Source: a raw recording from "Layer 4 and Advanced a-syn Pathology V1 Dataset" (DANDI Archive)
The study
Alpha-synuclein preformed fibrils, which seed Lewy-like aggregates, were injected into mouse primary visual cortex (V1), and neuronal calcium was imaged there in vivo, in layer 4 at 3-6 months and at an advanced stage at 11-13 months.

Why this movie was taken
It is one of many runs, with or without visual stimulation, collected to follow activity; it was not chosen for its content. Live Thy1-jRGECO1a mouse 1166, 12 months after injection; fibrils or control is not stated. The run is labelled DG, read as drifting gratings; stimulus times are not stored. Two-photon imaging of jRGECO1a, a red calcium indicator in excitatory neurons that brightens when they fire and does not label aggregates. Left: fluorescence, fixed contrast. Right: same field, dF/F above each pixel's 30th percentile in this clip, black 0% to white +33%; fine speckle is noise, embossed edges are tissue motion. 150 frames, 0-59.6 s, about 0.4 s apart, excerpted from a longer run (raw frames 142-741 of 1500 at 10 Hz). Four raw frames averaged per frame, rigidly aligned, smoothed in time and space, so brief events are blurred; bleaching not corrected. Scale not recorded; orientation may be rotated or mirrored.

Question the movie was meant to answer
Does calcium signal in these V1 neurons change during the visual stimulation run, and if so where and when?

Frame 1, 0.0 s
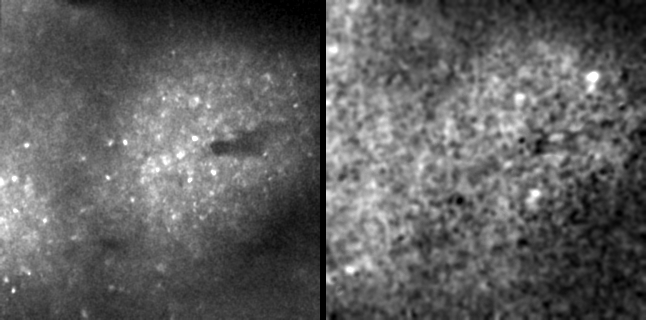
The excitatory neurons of this V1 patch are mostly quiet, with only a few cells or processes apparently active. jRGECO1a reports firing indirectly: action potentials open voltage-gated calcium channels, calcium binds the sensor, and pumps and buffers then clear it. In Thy1-jRGECO1a mice the signal halves in only 0.1-0.2 s after the last response peak (PMC6181368), so a spot that stays bright over several frames probably keeps firing, allowing for the time averaging here. Around the cell bodies, densely packed dendrites and axons form the neuropil, whose pooled calcium gives the haze between them. A dark, elongated gap among the labelled cells is probably a blood vessel, which lacks indicator; the broader dim areas may be vessel shadow or tissue out of the focal plane.

In healthy mouse V1, drifting gratings drive neurons selectively by orientation and direction, so a stimulus should recruit sparse subsets of cells, often with a shared neuropil rise. Alpha-synuclein seeding could disturb that through synaptic dysfunction or cell loss, but this animal's treatment is unknown.

Many bright puncta stay near baseline in dF/F, so brightness alone does not mark firing; jRGECO1a collects in lysosomes in these mice (PMC6181368), and lipofuscin could add to that with age. A few compact spots, including a pair beyond the vessel, exceed baseline and probably reflect recent firing. The neuropil is modestly raised over much of the patch, from weak shared input or because little bleaching has occurred yet.

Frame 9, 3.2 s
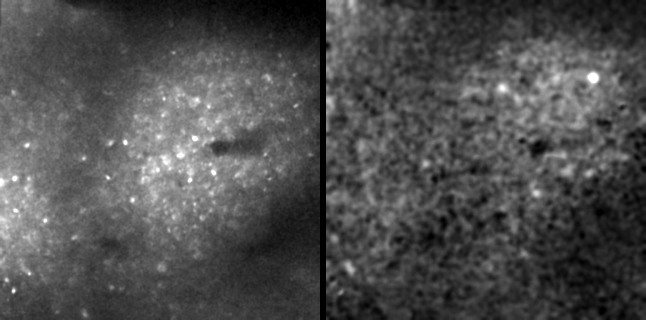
The neurons join a brief shared rise and fall back together, around one cell that stays active throughout. In the outer pair, one member stays roughly 60-85% above its surroundings from 0.0 to 3.2 s, far longer than a single jRGECO1a transient should last, so it is probably firing repeatedly; a slow calcium elevation is also possible. Its neighbour fades by about 1.6 s, as expected once firing stops and calcium is cleared.

After a small dip at 1.6 s, the neuropil climbs to its highest level so far at 2.4 s, and several cells switch on with it between 2.0 and 2.8 s. The strongest, toward the far lower edge, rises about 65%. Others lie closer to the patch centre, just inward of the outer pair, just past the vessel, and below and beyond it. Most have weakened by 3.2 s, when the whole field has lost about 6%, the neuropil staying highest around the persistent cell.

Shared synaptic input that comes and goes within a second would explain this joint rise better than bleaching, which cannot reverse. The fall also reaches poorly labelled tissue, where out-of-focus neuropil or stray light may contribute. Without stimulus times, one such event cannot be tied to a grating.

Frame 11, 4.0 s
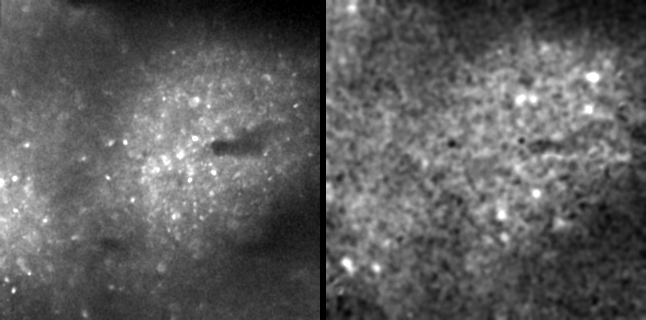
The patch enters a second shared active state with a largely different set of neurons: a scattered subset and the surrounding neuropil rise together. Two adjacent spots on the near side of the vessel, one of them already active at 1.6 s, brighten by 3.6 s and are strong at 4.0 s. Another joins near the persistent cell, as do several below the vessel and toward the far lower edge of the field. The brightest of these also gain raw fluorescence, as expected if bursts of spikes load the cell bodies or processes with calcium. The persistent cell stays high, while the cells that led the rise at 2.4 s have mostly faded.

The neuropil climbs about 4% over 0.8 s across most of the patch, reversing its dip at 3.2 s. Bleaching cannot produce that recovery, and the tissue barely moves, so shared synaptic input becomes more likely. Sparse recruitment over a common rise would suit a grating response, but a spontaneous or arousal-linked event would look similar.

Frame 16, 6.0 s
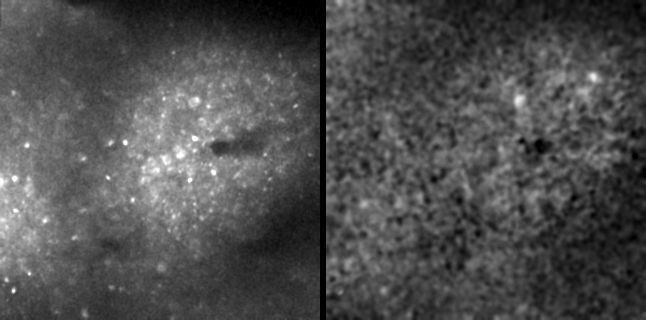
The coordinated event is ending, and the neurons leave it at different times. The pair toward the far lower edge loses most of its signal by 4.8 s. Below the vessel, one cell or process peaks near 4.4 s at over 50% above its surroundings and is gone by 5.6 s, its raw fluorescence falling too, while its neighbour is still partly raised then. Of the two adjacent spots on the near side, one fades by 4.8 s, but the other stays strong to 5.6 s. Short decays fit calcium clearance after a burst; the longer ones probably need continued spiking.

The persistent cell declines from about 4.8 s and has lost roughly half its signal by 6.0 s, which argues against a fixed calcium overload, though it is still well above baseline. The neuropil sinks with these cells and is clearly lower by 6.0 s, consistent with shared input withdrawing. A spot near the lower edge brightens briefly around 5.2-5.6 s, so firing has not stopped entirely.

The vessel shows no clear change in width or contrast, so nothing here points to dilation.

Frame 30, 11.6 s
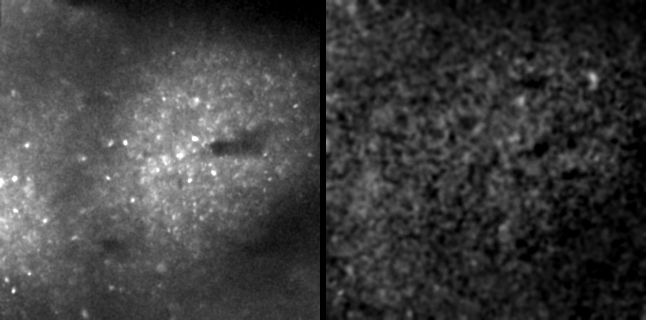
The patch goes through another broad active phase and then falls quiet, and a few cells begin to repeat at a regular interval. The neuropil dips at 7.2 s, stays raised from 7.6 to 10.4 s, then loses about 6% by 11.6 s, which fits shared input returning and withdrawing; the tissue hardly moves meanwhile.

The cell just inward of the outer pair and the one below and beyond the vessel, both active near 2.6 s, fire together again at about 6.8 s and near 10.6 s. Three joint bursts roughly 4 s apart suggest a repeating drive, such as a visual stimulus, but three are too few to be sure.

Other cells keep their own timing. The persistent outer cell returns to about 40% at 6.8-7.2 s, halves by 8.8 s and recovers by 10.4-10.8 s, never quite reaching baseline, so it fires intermittently. A rounder cell body closer to the patch centre, the one that outlasted its neighbour at 5.6 s, falls low at 6.8 s, is strong from 8.0 to 9.6 s, peaking near 8.8 s, and is gone by 10.8 s, suggesting a sustained spike train. By contrast, a spot beside the vessel rises only from about 9.2 to 10.0 s, more like a brief burst.

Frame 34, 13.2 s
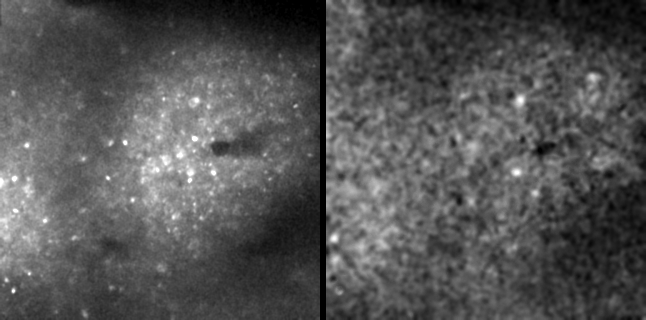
The patch leaves its quiet spell and enters another shared active phase. The neuropil sinks further at 12.0 s, so the low noted at 11.6 s was not the bottom. It stays low at 12.4 s, then climbs steeply through 12.8 and 13.2 s across most of the field, least in the dim area below the vessel.

Individual neurons join unevenly. The outer, intermittently firing cell weakens during the trough and recovers by 12.8 s. The rounder cell nearer the vessel keeps a weak signal through the trough and strengthens by 13.2 s. Below the vessel, a compact cell or process barely above background at 12.8 s becomes strong at 13.2 s, gaining raw fluorescence too, as expected from a burst. A neighbour farther from the vessel, last strong at 4.4 s, brightens with it.

Shared synaptic drive, from a grating or arousal, is the likeliest cause. The tissue stays in place during this swing, so movement explains it poorly. The vessel lumen brightens as well; lumens normally carry out-of-focus neuropil signal (PMC5519560), so part of the rise probably comes from neuropil above and below the focal plane.

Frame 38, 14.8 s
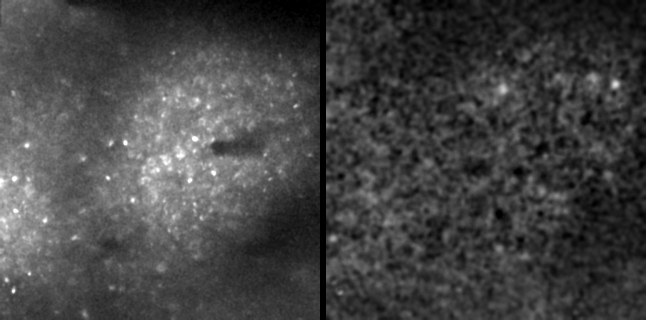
This shared phase ends, and firing passes from one small set of neurons to another. The neuropil holds its rise to 13.6 s, then sinks steadily to 14.8 s across most of the patch. The compact cell or process below the vessel peaks at 13.6 s, is weaker at 14.0 s and is gone by 14.4 s, its raw fluorescence falling too, as expected when a short burst ends and calcium is cleared. The rounder cell nearer the vessel fades by 14.4 s, and a spot at the field edge dims more slowly.

Against that decline, a cell on the outer flank of the intermittently firing cell appears at 14.0 s, peaks near 14.4 s at about 50% above its surroundings and is still bright at 14.8 s. It is not the original partner, which lies much closer. The cell toward the patch centre that fired at 2.4 s brightens at 14.4-14.8 s, and the cell just inward of the outer pair and the one beyond the vessel rise weakly once more, about 4 s after their last burst.

Two groups firing in turn would fit different tuning or opposite responses to parts of a stimulus. The tissue hardly shifts, so movement does not explain these opposing changes.

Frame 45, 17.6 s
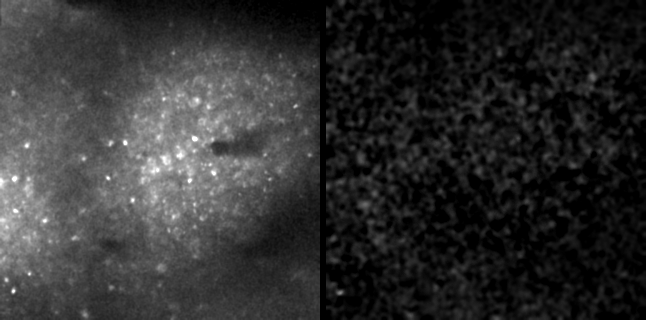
The patch passes through another brief shared rise and then drops to its quietest state since about 12 s. The handover set goes first: the cell flanking the outer, intermittently firing cell is gone by 15.2 s, and the one brightening toward the patch centre at 14.8 s has faded by 15.6 s. New cells replace them. A cell or process below the vessel appears at 15.2 s, is strong at 15.6 s and lost by 16.0 s, with only a weak spot there at 16.8 s, so its burst precedes the neuropil peak. Others on the near side and beside the vessel brighten around 15.6-16.0 s.

The neuropil peaks near 16.0 s, most strongly around these cells and least below the vessel, suggesting spatially uneven shared input. It then falls almost everywhere by 17.6 s. The outer cell remains faintly active, outlasting the rest. The tissue shifts only slightly, so clearance after input withdraws is the likelier reason for the fall, with out-of-focus neuropil spreading it into the dim areas.

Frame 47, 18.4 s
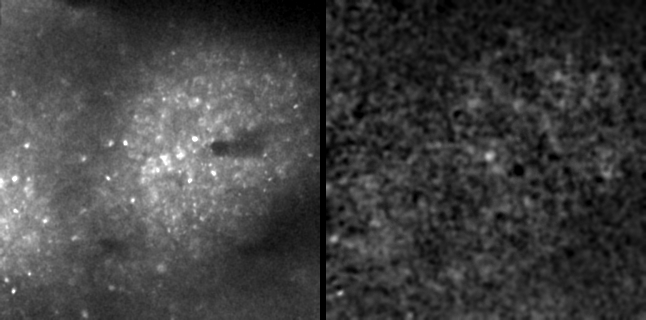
The patch leaves its quiet state and begins another shared rise in which a few neurons stand out. The neuropil lifts almost everywhere within 0.4 s, by 18.0 s, and climbs a little further by 18.4 s, most clearly beyond the vessel and in the densely labelled tissue on the opposite side. Renewed shared input would explain this, and the rebound shows that the low at 17.6 s was not lasting loss of signal. Even the dim areas rise, although the tissue barely moves, so out-of-focus neuropil or stray light probably adds to the change.

On the near side of the vessel, a compact cell or process, barely distinct at 17.6 s, appears at 18.0 s and strengthens by 18.4 s; that growing signal fits spiking that continues across both frames. The cell just inward of the outer pair and the one below and beyond the vessel rise with it, again about 4 s after their last burst. That makes five joint bursts at nearly equal intervals, and a repeating external drive now looks more likely than chance network turnover. The outer, intermittently firing cell no longer stands out, so it does not seem to be driving this phase.

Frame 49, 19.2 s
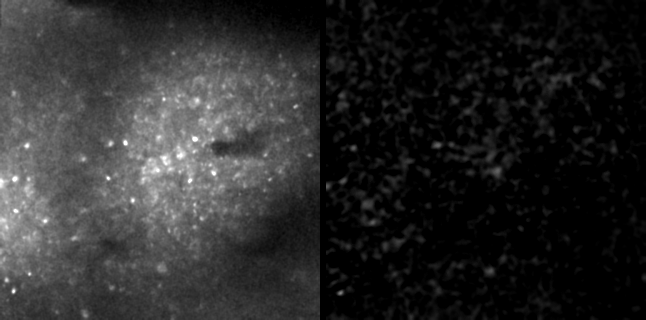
The shared rise collapses within 0.8 s, and the leading neuron falls silent with it. The neuropil drops at 18.8 s and again by 19.2 s, about 7% in all, leaving much of the patch, especially beside and below the vessel, at or below baseline. Similar lows came near 3.2, 7.2, 12 and 15.2 s, so this one fits a roughly 4 s rhythm better than random turnover, as a repeated stimulus would produce. Withdrawal of shared input and calcium clearance would lower the neuropil; the tissue hardly moves, so a focus shift is not needed.

The leading cell or process weakens by 18.8 s and is nearly gone by 19.2 s, as expected after a burst ends. Its immediate neighbour, faint at 18.4 s, is clearer at 18.8 s and outlasts it, suggesting slightly later firing. A rounder cell body toward the lower edge becomes distinct by 19.2 s, though only weakly, partly because its surroundings have darkened. A thin row of signal leading toward the pair persists; it could be an active neurite, or movement beside bright puncta.

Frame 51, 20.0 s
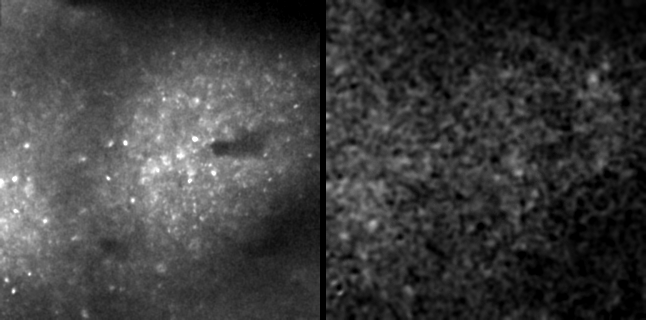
The patch begins another shared rise, this time strongest away from the vessel. The neuropil lifts modestly by 19.6 s, mainly in the densely labelled tissue on the opposite side, then by nearly 5% over most of the field at 20.0 s, least in the dim area below the vessel. Returning synaptic input could recruit the neuropil unevenly like this, and the tissue stays in place during the second step, so a focus shift is not a good explanation for it.

Local activity is clearer. Below the vessel's near end, the compact cell or process that burst at 13.2-13.6 s jumps from silence at 19.6 s to a strong signal at 20.0 s. Beyond the vessel, the outer, intermittently firing cell emerges weakly and strengthens by 20.0 s. In the densely labelled tissue, another compact cell or process also gains signal across both frames, and another joins nearby at 20.0 s. The cells that burst at 18.4-18.8 s are silent again, so early- and late-firing groups seem to alternate. The leading cell's neighbour fades by 19.6 s, its burst apparently over. The thin row beside bright puncta also disappears, so its nature stays uncertain.

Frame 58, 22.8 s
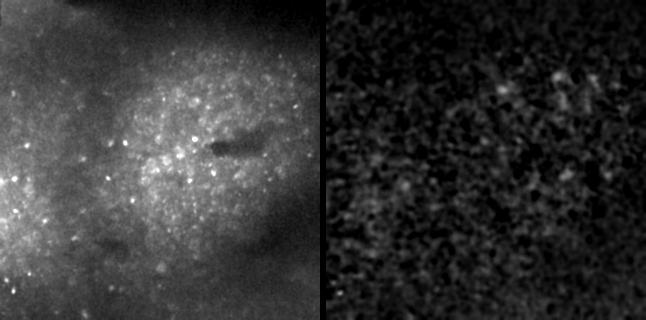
The shared rise holds a plateau and then collapses, while firing shifts to a different small group of neurons. The neuropil strengthens to 20.4 s, including around the vessel, and stays high, with a slight second peak at 22.0 s. The first-recruited cells do not last as long: the compact cell or process in the densely labelled tissue weakens by 20.8 s, and the one just below the vessel's near end, strongest at 20.4-20.8 s, is lost by 22.0 s, fitting a burst followed by calcium clearance.

A cell on the outer cell's side of the patch, nearer the centre, then emerges diffusely at 22.0 s and becomes compact and strong at 22.4 s. Two others join, one just inward of the outer pair and one just past the vessel; the former holds to 22.8 s while the latter weakens. These three also fired together at 2.4 s, so the handover repeats a set of cells, as a returning stimulus could do.

The neuropil then drops about 4% within 0.4 s by 22.8 s, even in dim tissue, with little movement. Withdrawn input fits, with out-of-focus neuropil or stray light carrying the change into poorly labelled areas.

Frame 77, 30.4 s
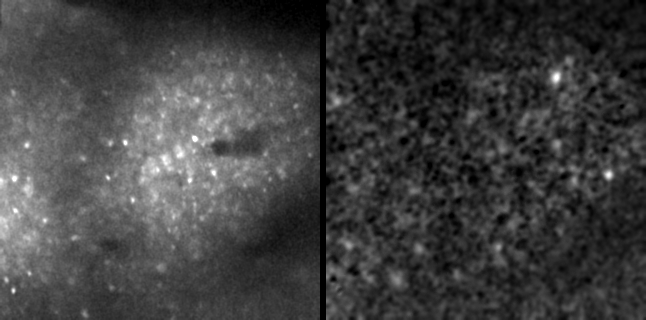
The patch alternates between lows and further active phases, each with a changing set of neurons. The late-firing cells from 22.8 s are gone or barely distinct by 24.0 s, and the field is lowest at 23.2-23.6 and 27.2 s. Between these lows the neuropil rises about 6%, from 24.4 to 26.0 s. Two cells below the vessel brighten first, near 24.4 s, another toward the densely labelled tissue follows at 25.6 s, and the cells inward of and flanking the outer pair fire at 26.4-26.8 s, so the early and late groups keep their order.

By 28.8 s the neuropil rises again, most clearly in the densely labelled tissue. Compact signals appear on both sides of the vessel's near end and fade by 30.4 s, though the tissue shifts sideways then, so only the one below the vessel, a repeating cell, is secure. At 30.4 s the cell just inward of the outer pair and the one below and beyond the vessel fire strongly, on their roughly 4 s schedule.

Several broader, weaker spots appear toward the lower edge, possibly cell bodies. Many raw puncta soften then, so a genuine focus shift may contribute to these and to the neuropil rise, but less plausibly to the two strong local signals.

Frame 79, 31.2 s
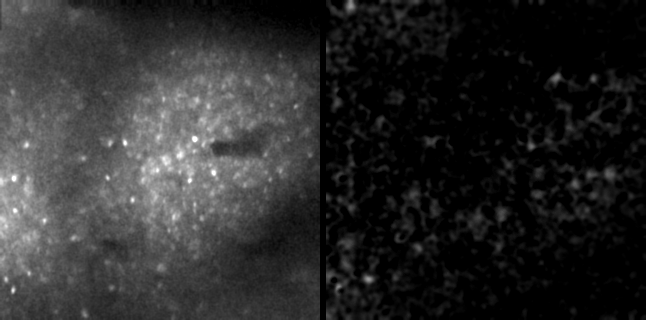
The shared active phase collapses within 0.8 s, and the two strongly firing neurons outlast the first part of the fall. The neuropil drops by 30.8 s while the cell near the outer pair and the one below and beyond the vessel stay bright. By 31.2 s both have dimmed sharply to weak remnants. Ending bursts and calcium clearance could explain this, but tissue movement probably exaggerates it: even poorly labelled tissue falls to baseline, one far corner stays raised, and the vessel and puncta change outline.

Local signals differ from this general loss. A small group between the vessel and the second cell becomes clearer at 30.8 s and persists weakly at 31.2 s, possibly neighbouring cells or processes firing slightly later. Near the lower edge, the broader spot fades, while a compact one beside it strengthens by 31.2 s against the falling background. That suggests a small handover, although displacement of a bright punctum remains possible.

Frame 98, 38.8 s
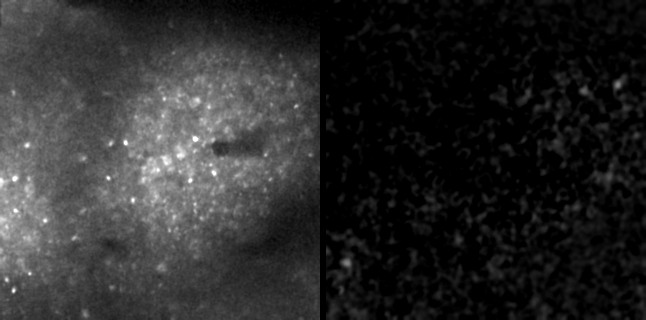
The patch stays in a low-signal state, with scattered bursts instead of another strong shared phase. The neuropil recovers modestly by 32.4-33.2 s, when two compact cells or processes below the vessel stand out. The one nearer the vessel peaks near 32.8-33.2 s and is gone by 34.0 s, fitting a burst followed by calcium clearance. Its neighbour farther from the vessel is strong to 33.6 s, silent at 34.4 s and strong again at 36.4-37.2 s, suggesting bursts about 4 s apart. Several sites toward the lower part of the field also brighten near 32.8-33.2 s. The cell just past the vessel that fired at 2.4 and 22.4 s bursts to about 30% at 34.4-34.8 s.

At 35.2 s nearly the whole field sits at or below baseline. Withdrawn input fits, though the tissue jitters sideways through much of this interval and may disturb weak signals. The neuropil rebounds by 36.0 s and sinks again by 36.8-37.6 s, so the quiet is not a steady decline from bleaching.

By 38.8 s firing appears on the outer side of the patch, including the cell flanking the outer one that was strongest at 14.4 s, and near the lower edge, away from the compact signal of 31.2 s. With little neuropil rise, these look like responses of a few cells.

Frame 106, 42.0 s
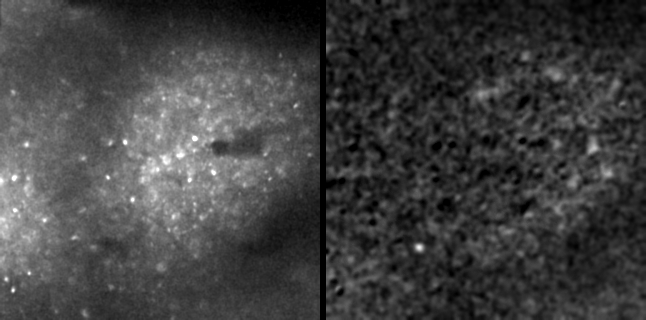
The patch moves from isolated bursts into another shared active phase. The sites active at 38.8 s are weak or gone by 39.2 s. At 40.0 s, two compact cells or processes below the vessel's near end light up together against quiet neuropil. Both weaken by 40.4 s and are barely visible by 40.8 s, fitting brief bursts followed by calcium clearance. A thin extension from the brighter one could be its dendrite. A cell just beyond the vessel appears at 40.4 s and stays active through 41.6 s, probably with repeated spikes.

The neuropil rises first in the densely labelled tissue on the opposite side, from 40.0 s, then across the field by 41.6-42.0 s, suggesting staggered shared input. At 42.0 s, new cells replace the one beyond the vessel, and a compact signal in the dim tissue between the labelled areas strengthens. Poorly labelled tissue also rises and bright puncta lose signal, so a focus shift probably inflates the late neuropil increase, though not the earlier bursts.

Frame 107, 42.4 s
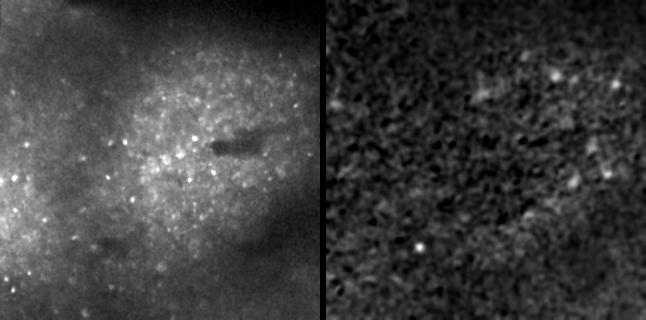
The field-wide rise now gives way to sharper local firing: several neurons strengthen while the neuropil around them begins to subside. Below the vessel, two compact cells or processes, both diffuse at 42.0 s, stand out clearly by 42.4 s. On the vessel's other side, two more spots brighten, one already weakly active and one barely distinct before. The signal just past the vessel's far end weakens, so these cells are not rising and falling together. Staggered spiking under shared input would produce this, with calcium still building in some cells as it clears from another. Three of these cells, including the one inward of the outer pair and the one flanking the outer cell, have fired at this point of the roughly 4 s rhythm before, which favours a repeating drive.

The compact signal in the dim tissue between the labelled areas strengthens slightly further, consistent with continued firing. The neuropil falls slightly, mainly through the patch centre, but stays raised below the vessel near the active cells. Many bright puncta still read low, so the small tissue shift has not fully reversed; it explains the neuropil change better than the opposing local changes.

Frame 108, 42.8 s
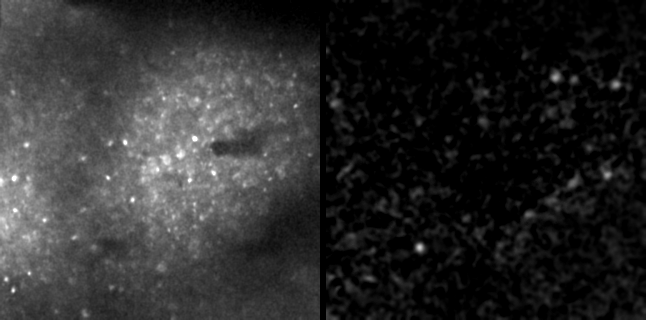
The shared active phase ends abruptly, leaving a handful of neurons still loaded with calcium. Within 0.4 s the field loses more than 5% and the neuropil drops to or below baseline across most of the patch, keeping only a faint lift below the vessel and in parts of the densely labelled tissue opposite. The fall comes at the same point of the roughly 4 s rhythm as earlier ones, so input withdrawing at the end of a repeating drive is the likeliest cause. Poorly labelled tissue darkens as well; out-of-focus neuropil, stray light or the partial return of the tissue shift may contribute there.

The cells do not fall equally. The signal past the vessel's far end is nearly lost, and a broader one on the near side breaks up. The two compact cells or processes below the vessel weaken but persist, as do the two brighter spots on its other side, while the spot in the dim tissue barely declines. That fits bursts that ended at different times, or continued firing in a few cells; neighbouring frames are blended, so 0.4 s is too short to separate the two.

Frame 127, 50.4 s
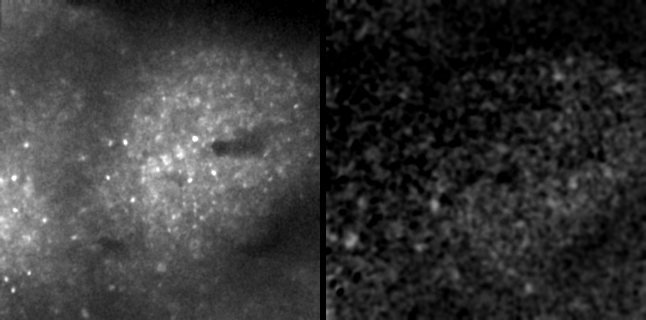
The patch spends much of this interval at low signal, broken by two bursts from the same small group of neurons, before another field-wide rise. The cells left active at 42.8 s are lost by 44.0 s, when almost everything is below baseline, even poorly labelled tissue.

Near 45.2 s three compact cells or processes below the vessel light up together, and a fourth site near the lower edge, far from them, is among the strongest, at about 40%. All are weak or gone by 46.4 s. The cell just inward of the outer pair fires at 46.8 s as they fall silent. The three below the vessel are active again around 49.2 s, the strongest reaching about 50%, with another nearby. Two of them also fired together at 40.0 s. The strongest gains raw fluorescence each time, fitting repeated spike bursts. With little neuropil rise, a repeating drive about every 4 s, as a visual stimulus would give, explains the recurrence better than local coupling alone, though some sites may be parts of one cell.

At 48.0 s the neuropil lifts weakly toward the opposite side. By 50.4 s it rises most beyond and below the vessel, while the group has faded. The tissue shifted slightly just before, so movement may inflate this last rise.

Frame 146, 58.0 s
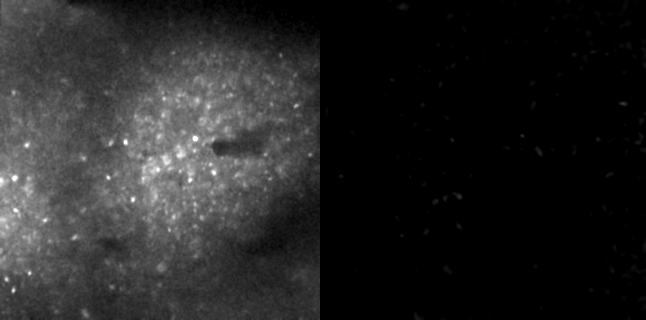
The patch loses its shared signal and stays subdued, with only isolated neurons still showing bursts. The field-wide rise of 50.4 s is gone by 51.6 s, leaving a weak patch beyond the vessel. The neuropil lifts only faintly near 54.0-54.4 s, mostly beyond and below the vessel and partly in poorly labelled tissue, then falls below baseline by 55.2-55.6 s.

Below the vessel, the pair of cells or processes that has fired together before is still working. The member farther from the vessel is active from about 52.4 to 54.0 s, with its partner faintly raised at the end, and both are gone by 55.6 s. At 56.8-57.6 s both return, the one nearer the vessel now stronger, and both fade by 58.0 s. That recurrence about 4 s later fits repeated bursts better than noise. Across the vessel, the cell toward the patch centre that fired at 2.4, 14.8 and 22.4 s lights up at 54.0-54.8 s.

Withdrawn shared input could explain the low field, but accumulated bleaching and slight tissue movement probably lower it too. Because signal below baseline reads as zero, weak firing may be hidden, so this is not proof of silence.

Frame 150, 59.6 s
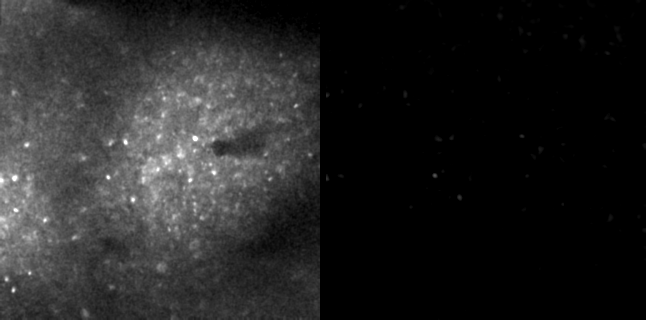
The patch ends the clip quiet, without another clear shared phase. The neuropil barely recovers at 58.4-58.8 s: a few weak spots appear beyond and around the vessel, and nearly all are gone by 59.2 s. One of them is the cell just inward of the outer pair, which rises nearly 20% in both frames at its usual point of the 4 s rhythm, so a small burst is likely. The signal along the vessel's edge, and the speckle in poorly labelled tissue, fit slight movement or a field-wide brightness change better than firing.

The two clearest signals left at 59.6 s sit on bright puncta that do not visibly brighten in raw fluorescence while the surrounding neuropil dims. Small movement, or lysosomal or lipofuscin signal that fades less than the neuropil, explains them at least as well as spiking.

Over the minute, calcium changed repeatedly, and many of those changes recurred every 4.0 s in two groups of cells firing at different points of the cycle. The same rhythm appears in other grating runs but not in a spontaneous run from this mouse, so it is probably the stimulus cycle. Which part of the cycle was the grating is not recorded, and without treatment nothing can be assigned to alpha-synuclein.

